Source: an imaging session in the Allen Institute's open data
# A quiet cortical neuron whose inputs see the grating, and seem to shift with the eye

Near the top of one mouse's visual cortex sits a neuron that barely responds to drifting gratings. During 24 minutes of them, its cell body produced 34 clear calcium events, no more often with a grating on the screen than without. Its dendrites, meanwhile, were receiving a detailed account of the stimulus. The glutamate arriving at 267 sites identified the direction of motion on 99% of trials. Its timing was precise enough to reveal what appear to be shifts of the mouse's gaze by a few degrees, although the data include no record of the eye.

One reason for the quiet cell body may be that a grating mostly changed which inputs were active. Some axons released more glutamate, others released less, and the average signal rose by about 2% at most.

## The cell and the experiment

A cortical neuron receives thousands of excitatory synapses, each releasing glutamate when a spike in the sending axon succeeds in triggering it. This neuron carried a fast glutamate indicator, iGluSnFR4f, on its membrane. In other work, that indicator detects single vesicles in the living brain (Nature Methods, 2025; PMC12904790). Each flashing site on a dendrite therefore reports, approximately, the output of one sending cell. It does not report the voltage that results, and inhibition is invisible. A red calcium indicator, jRGECO1a, gave a rough measure of firing at the cell body.

The dendrites were imaged with a SLAP2 two-photon microscope in two simultaneous planes, nominally 80 and 91 µm deep. The sites lay 14 to 91 µm from the centre of the cell body. Depth and shape suggest an excitatory cell at the top of layer 2, but its type was not confirmed.

The mouse, a 16-week-old wild-type male, was head-fixed on a running disc. It saw full-field gratings drifting in eight directions, with one bright bar every 25 degrees of visual angle and two bars passing per second. Each direction and a blank appeared 50 times, in shuffled blocks, for two seconds with one-second gaps. Stimulus times matched a light-sensor record, and response latency held within 10 ms across the session. Running and pupil size were unavailable, so episodes of image movement stand in for body movement. Signal sizes below are percentages of a site's typical brightness.

## Gratings redistribute excitation

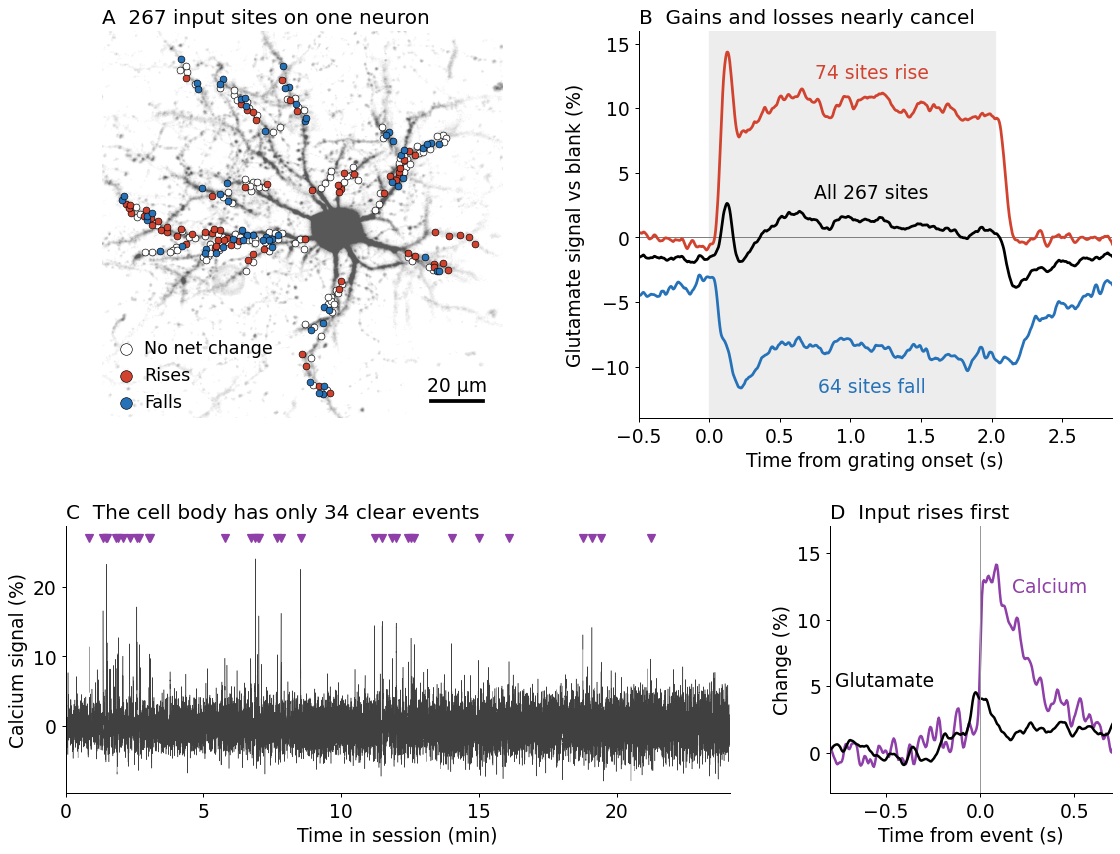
Averaged over directions, gratings raised glutamate at 74 sites (28%) and lowered it at 64 (24%), compared with blanks. The mean rise was 9.8% and the mean fall 9.2%. The two kinds were intermingled along the branches (panels A and B).

Across all 267 sites, the net change was 0.5%, with a 95% confidence interval from −0.8% to 1.8%. Against the half second before each grating it was 2.3%, and in the strictest comparison, which combines the two references, it was 1.8%. The cancellation is thus close, but probably leaves a small net rise.

The near-equal counts depend on the reference. Against the preceding half second, about 135 sites rose and 59 fell, and in the strictest comparison 63 rose and 24 fell. Of the 64 sites suppressed relative to blanks, 44 also fell below their own starting level. A few of the others responded to the start of the blank itself, perhaps to the timing signal shown to the light sensor.

The falls look like lost release. At suppressed sites, large glutamate transients dropped from a median of 0.79 per second during blanks to 0.38 during gratings. At excited sites they rose from 0.23 to 0.62. Over the whole sample the mean rate barely changed, from 0.52 to 0.54. The inputs that gratings turned down were those most active during blanks. In the 28 s before the first grating, however, they were only about two thirds as active as in the early blanks, so some of that activity may reflect a rebound from stimulation or a change in the mouse's state.

General dimming of the tissue does not explain the falls, since green fluorescence at the cell body changed by only −0.1%. Sites picked on half the repeats kept their sign on the other half in at least 94% of cases. The pattern held early and late in the session, and away from movement.

The total swung most at the edges of the stimulus. Excited inputs reached half their onset peak at 80 ms. Total glutamate peaked at 130 ms, about 4% above its starting level, and was back at that level by 215 ms, as suppression approached its deepest. It then rose again and stayed 2–3% above its starting level. When the grating vanished, excited inputs stopped within about 0.2 s, while suppressed inputs took a second or more to recover. Total glutamate therefore dipped about 4% below its blank level.

A likely mechanism is competition upstream. A full-field grating drives the cells it suits and recruits inhibition that quiets other active cells. Suppression reached half its depth by 85 ms, almost as early as excitation, so it might also be inherited from the thalamus or retina. The recording cannot distinguish these origins.

## The cell body follows brief surges more than gratings

The cell body produced about 1.5 detectable events per minute (panel C), and stricter or looser thresholds gave totals from 24 to about 50. Of its 34 clear events, 20 fell during gratings, where chance predicts 19. Its average calcium signal differed between gratings and blanks by only about 0.1%. There was a hint of a preference for motion at 270°, which drew six of those 20 events and raised calcium 1.1% above its starting level. That response did not differ significantly from the blank, nor did the directions differ from one another.

The events were nonetheless tied to input (panel D). In the 100 ms before one, mean glutamate rose by 2.9%, more than at random times (p = 0.002) or at matching moments in other repeats of the same stimulus. The rise came mostly in the last 50 ms, appeared in both planes and was spread over 71% of sites. It was an unreliable predictor. Only about 20 of the 34 events followed a rise over those 100 ms, where chance gives 16, and of roughly 1,300 surges at least as large, only 1.4% came with an event.

A plausible explanation is that the cell rests well below threshold and fires when a passing network fluctuation coincides with favourable conditions, such as weak inhibition or input to unimaged branches. Single spikes may also have been missed. The red signal faded by about two thirds, and 24 of the events came in the first half of the session.

Such cells are common. Other work found that only about half the neurons in superficial layer 2/3 of mouse primary visual cortex respond to gratings, against about 90% in layer 4 (eNeuro, 2020; PMC7092962). This cell shows that a barely responsive cell body can have abundant visual input.

## Nearly every input is visual, but they favour no common direction

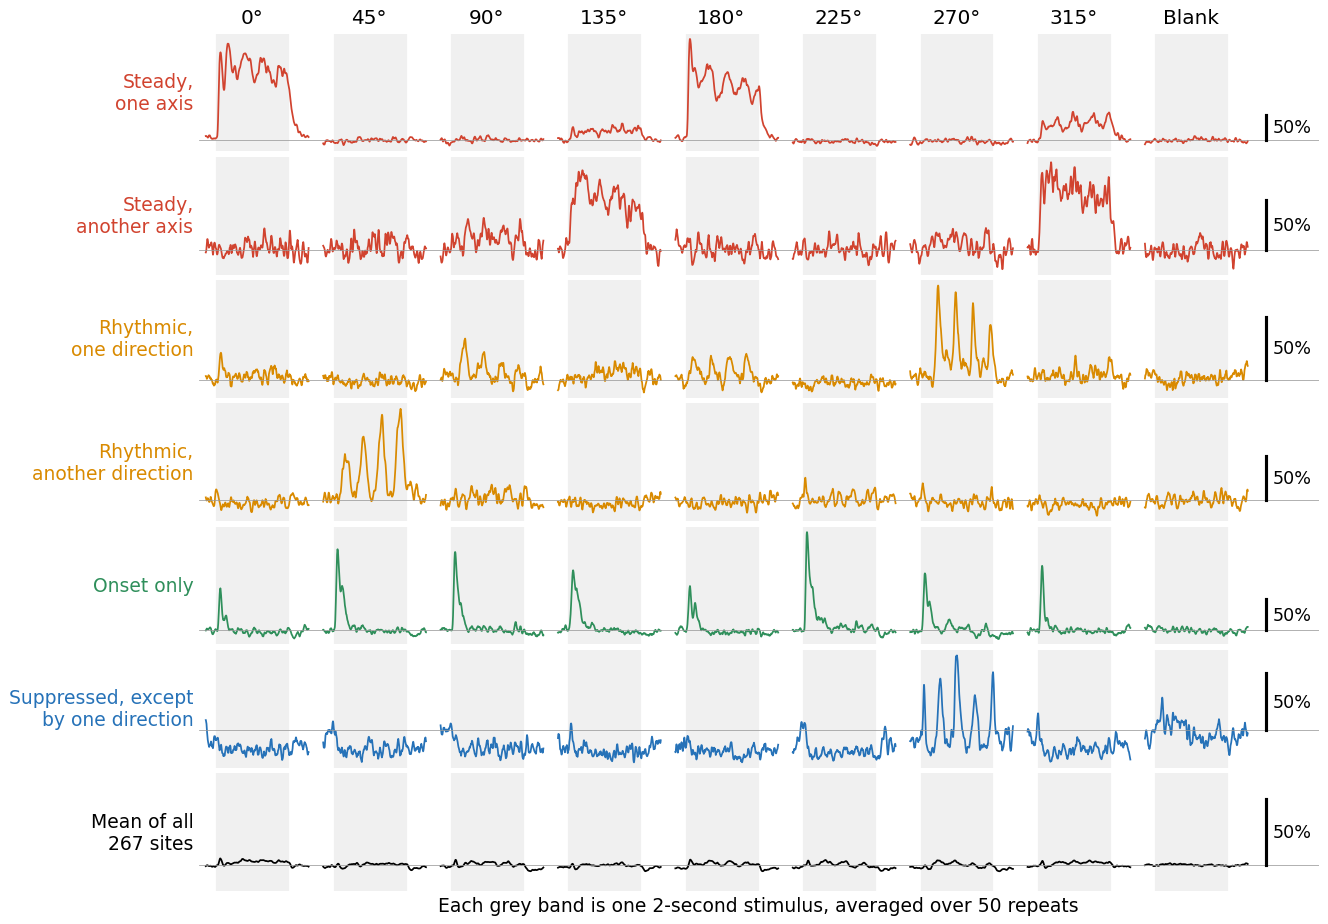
The figure shows six selected inputs and, at the bottom, the mean of all of them. Direction affected the response at 232 sites (87%), and 239 sites (90%) pulsed in time with the passing bars for at least one direction. A handful of sites gave a distinct burst when the grating ended. Even the suppressed inputs carried detail: 52 of the 64 followed the rhythm of the bars.

Inputs that ignored the screen were rare. Eighteen sites showed neither tuning nor a change in mean level, but 13 of those still followed the bars, and only one failed every test of visual influence. Sites were found by their activity, however, so silent synapses are missing from this count.

Preferences were spread around the compass. Among the 131 tuned sites excited by at least one direction, each direction was the favourite of between 11 and 23, consistent with an even spread. The pattern across all sites identified the direction on 99% of held-out trials, and on 73% from the first 200 ms alone. Twenty random sites gave 56%. The mean of all sites gave 15% from its level, close to the chance value of 12.5%, and 27% from its time course.

A neuron that weighted these inputs equally would lose most of that information. If the sample is typical, strong selectivity would need unequal synaptic strengths, selective inhibition or local amplification in the dendrites. The calcium record gives no clear sign that the cell achieved this for these gratings, though another stimulus might suit it.

## Inputs range from fast and steady to rhythmic and directional

Among the 84 most clearly driven sites, 19 gave a nearly steady response to their best grating, with a ripple smaller than 40% of the mean response. The other 65 pulsed more strongly with each bar. The two styles formed a continuum, but its ends differed in other ways.

Steady inputs were quick. Fifteen of the 19 reached half their peak within 100 ms, with a median of 75 ms. They responded almost equally to both directions along their preferred axis. On a scale from 0 for equal responses to 1 for one direction only, their median was 0.14. Rhythmic inputs scored 0.40 and took a median of 300 ms to reach half their peak, partly because they must wait for a bar to arrive. Stronger rhythm went with stronger direction preference even when the two were measured on separate repeats (rank correlations of 0.37 and 0.55 for the two splits).

These styles resemble the classical simple and complex cells of visual cortex. Simple cells respond when a bar lies in a particular place, whereas complex cells pool across places and respond throughout. This neuron probably samples both. The identities of the sending cells are a guess, and the indicator's own kinetics make the ripple an imperfect copy of their firing.

## The rhythm carries a likely signature of gaze

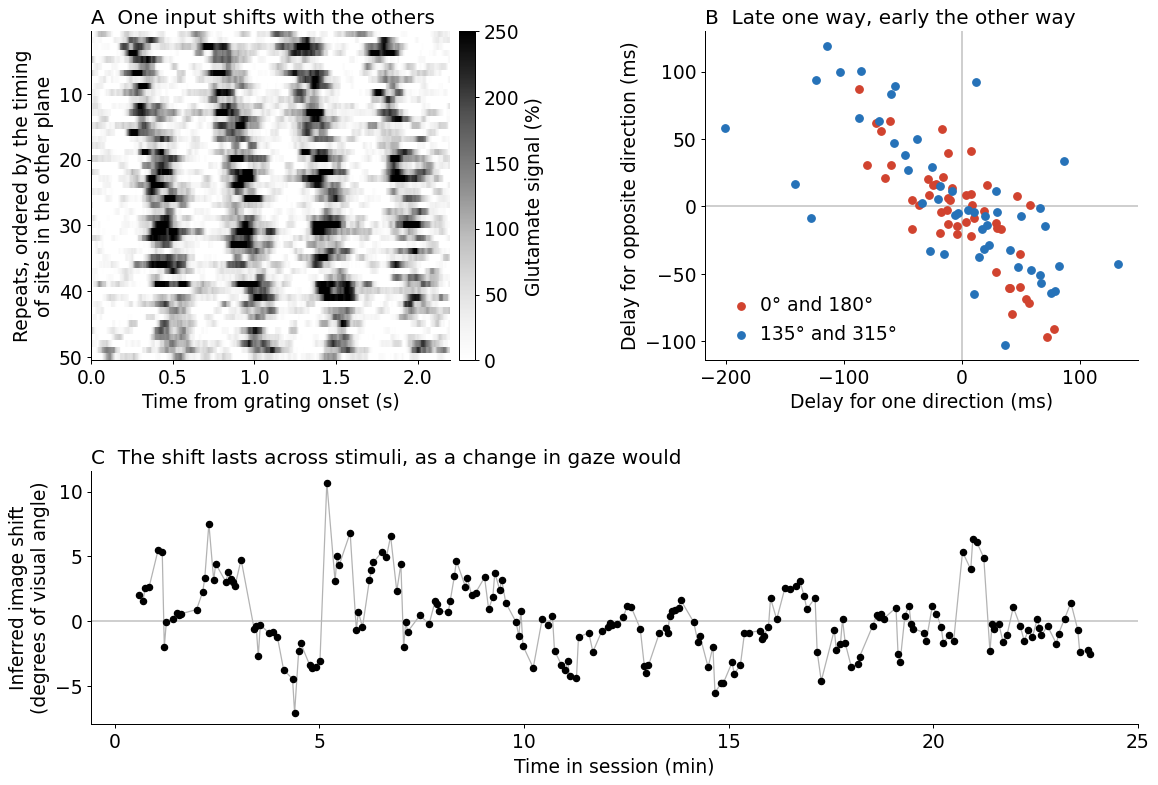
The rhythmic inputs did not pulse at quite the same time on every repeat, and they ran early or late together. The shared shift had a standard deviation of 41 ms, and separate estimates from the two planes agreed well (correlation 0.81). Panel A shows one input whose pulses slide by roughly 200 ms when its repeats are ordered using only sites in the other plane.

A clock error or a change in alertness would delay responses to all directions alike. Here, when inputs were late for one direction, they were early for the opposite direction in the same block (panel B). The correlation was −0.72 for each of the two axes of motion shown, and −0.52 and −0.31 for the other two. The onset burst also stayed put. Between groups of trials whose rhythms differed by 110 ms, it moved by only 5 ms.

A displacement of the image on the retina predicts exactly this. If the eye turns slightly, bars coming from one side reach each receptive field sooner, and bars from the other side reach it later. At this grating speed, one degree of displacement is worth 20 ms. One displacement per block, estimated from seven directions, predicted 50% of the timing variance for the eighth. A common delay predicted none.

The inferred displacement ran almost entirely along one axis, between the 135° and 180° directions of motion. Its standard deviation was 2.4 degrees along that axis and 0.6 degrees across it. It persisted from one stimulus to the next (correlation 0.75) and lost its memory over about 40 s (panel C). Head-fixed mice are known to move their eyes mainly along one axis, the horizontal, during attempted head turns (Current Biology, 2020; PMC7284311), though how the screen's axes lay relative to this mouse's eye is unknown.

Gaze is therefore the most probable cause, but it remains an inference. One expected sign was absent: the inferred jumps were not significantly larger across episodes of image movement (p = 0.17). If the reading is right, much of what looks like timing noise at these synapses is an accurate report of a displaced image.

The shifts also make inputs look steadier in averages than they are, and they explain part of an odd asymmetry. Inputs preferring the two axes nearest the inferred eye movement had a median ripple of 40% of their mean response, against 86% for the rest. With the shared shifts removed, the values were 53% and 94%. The remainder could reflect different kinds of sending cell, or a screen geometry that made the bars effectively finer along one axis.

## A few distant sites seem to share an axon

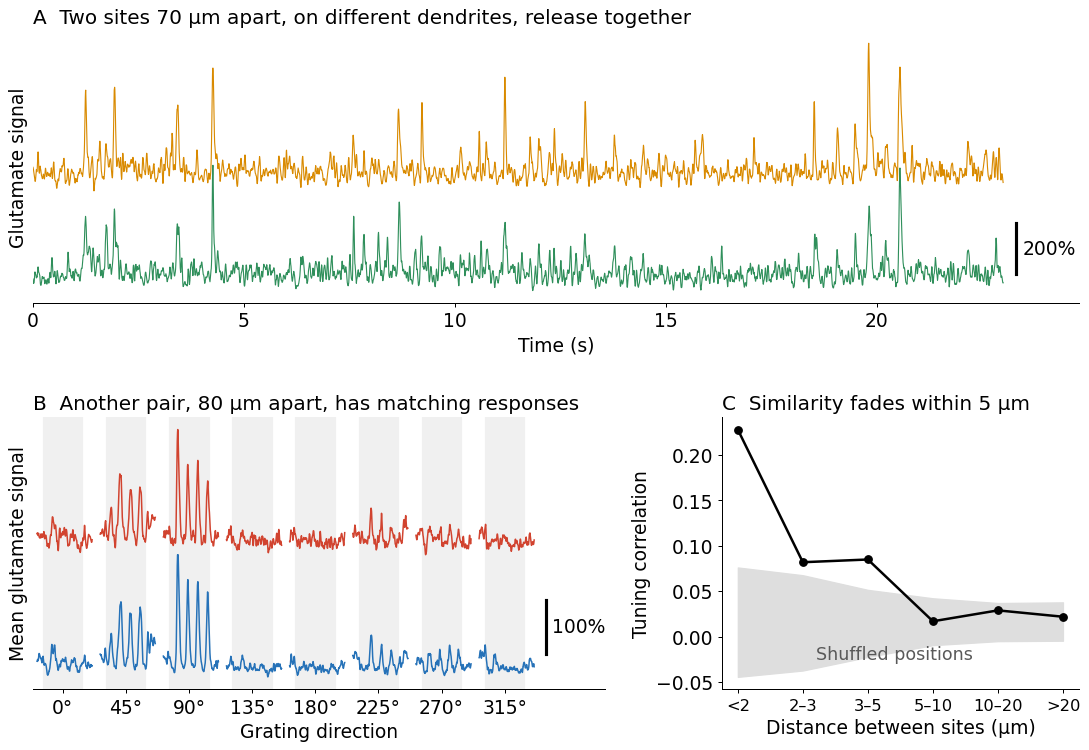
From moment to moment, distant sites were almost independent. Among 33,385 pairs more than 10 µm apart, the median correlation of fast fluctuations was 0.006. Twelve pairs stood out with correlations above 0.2, whereas no pair exceeded 0.07 when compared across different repeats of the same stimulus. These twelve involved 18 sites in seven small groups, and spanned 12 to 80 µm.

In the four strongest pairs, 33–40% of large transients at one site had a partner at the other within 20 ms. Shared stimulus drive predicted only 2–8%. One pair, 70 µm apart on different dendrites, released together again and again (panel A). Another, 80 µm apart and in different planes, had almost identical preferences and rhythms (panel B). Their coupling held during blanks and in periods free of image movement, and the distances exclude one site being seen twice. Oddly, the five strongest pairs lay along nearly the same direction in the image. Other pairs aligned that way were no more correlated than usual, which argues against a scanning artefact.

The simplest explanation is a single axon contacting the cell in two or three places, with release or its detection sometimes failing at each. Anatomy makes this plausible. In an electron-microscope reconstruction of mouse visual cortex, about 11% of connections between layer 2/3 pyramidal cells had more than one synapse, and paired contacts lay a median of 46.5 µm apart (eLife, 2022; PMC9704804). Tightly synchronised sending cells, or labelled axons crossing the imaged dendrites, could give a similar result.

## Neighbours resemble each other over only a few micrometres

Sites less than 2 µm apart had a mean tuning correlation of 0.23, measured across separate repeats (panel C). It fell to 0.08 at 2–5 µm. Beyond 5 µm on the same stretch of dendrite it was 0.02–0.03, no higher than with shuffled positions. Whole branches therefore showed no sign of specialising in a direction.

The short-range similarity should be read cautiously. Neighbours also shared fast fluctuations, as they would if light or glutamate spread between sites, or if one axon supplied both. Pairs within 5 µm that lacked this fast coupling kept a small similarity, 0.07 against 0.02 farther apart, so weak true clustering remains possible. Earlier studies found that mouse dendrites, unlike those of ferrets, do not cluster inputs by orientation (summarised in Nature Communications, 2021; PMC8239006). This cell departs little from that picture.

The two planes had similar mixtures of excited and suppressed inputs, though they were too close to test an effect of depth. Suppressed inputs made up 15% of sites within 30 µm of the cell body and 31% beyond 55 µm, a trend of borderline significance.

## What this one cell shows

This is one neuron in one mouse, seen through a small sample of its nearer synapses. Within that sample, gratings reorganised the pattern of excitation while raising its total only slightly, and the cell body showed no reliable response. That the first fact causes the second is a plausible guess, since synaptic strengths and inhibition went unmeasured. The firmer conclusion is that the cell's weak response did not come from a lack of information. Direction, the timing of individual bars and, probably, small shifts of the image on the retina were all present in the glutamate reaching its dendrites.

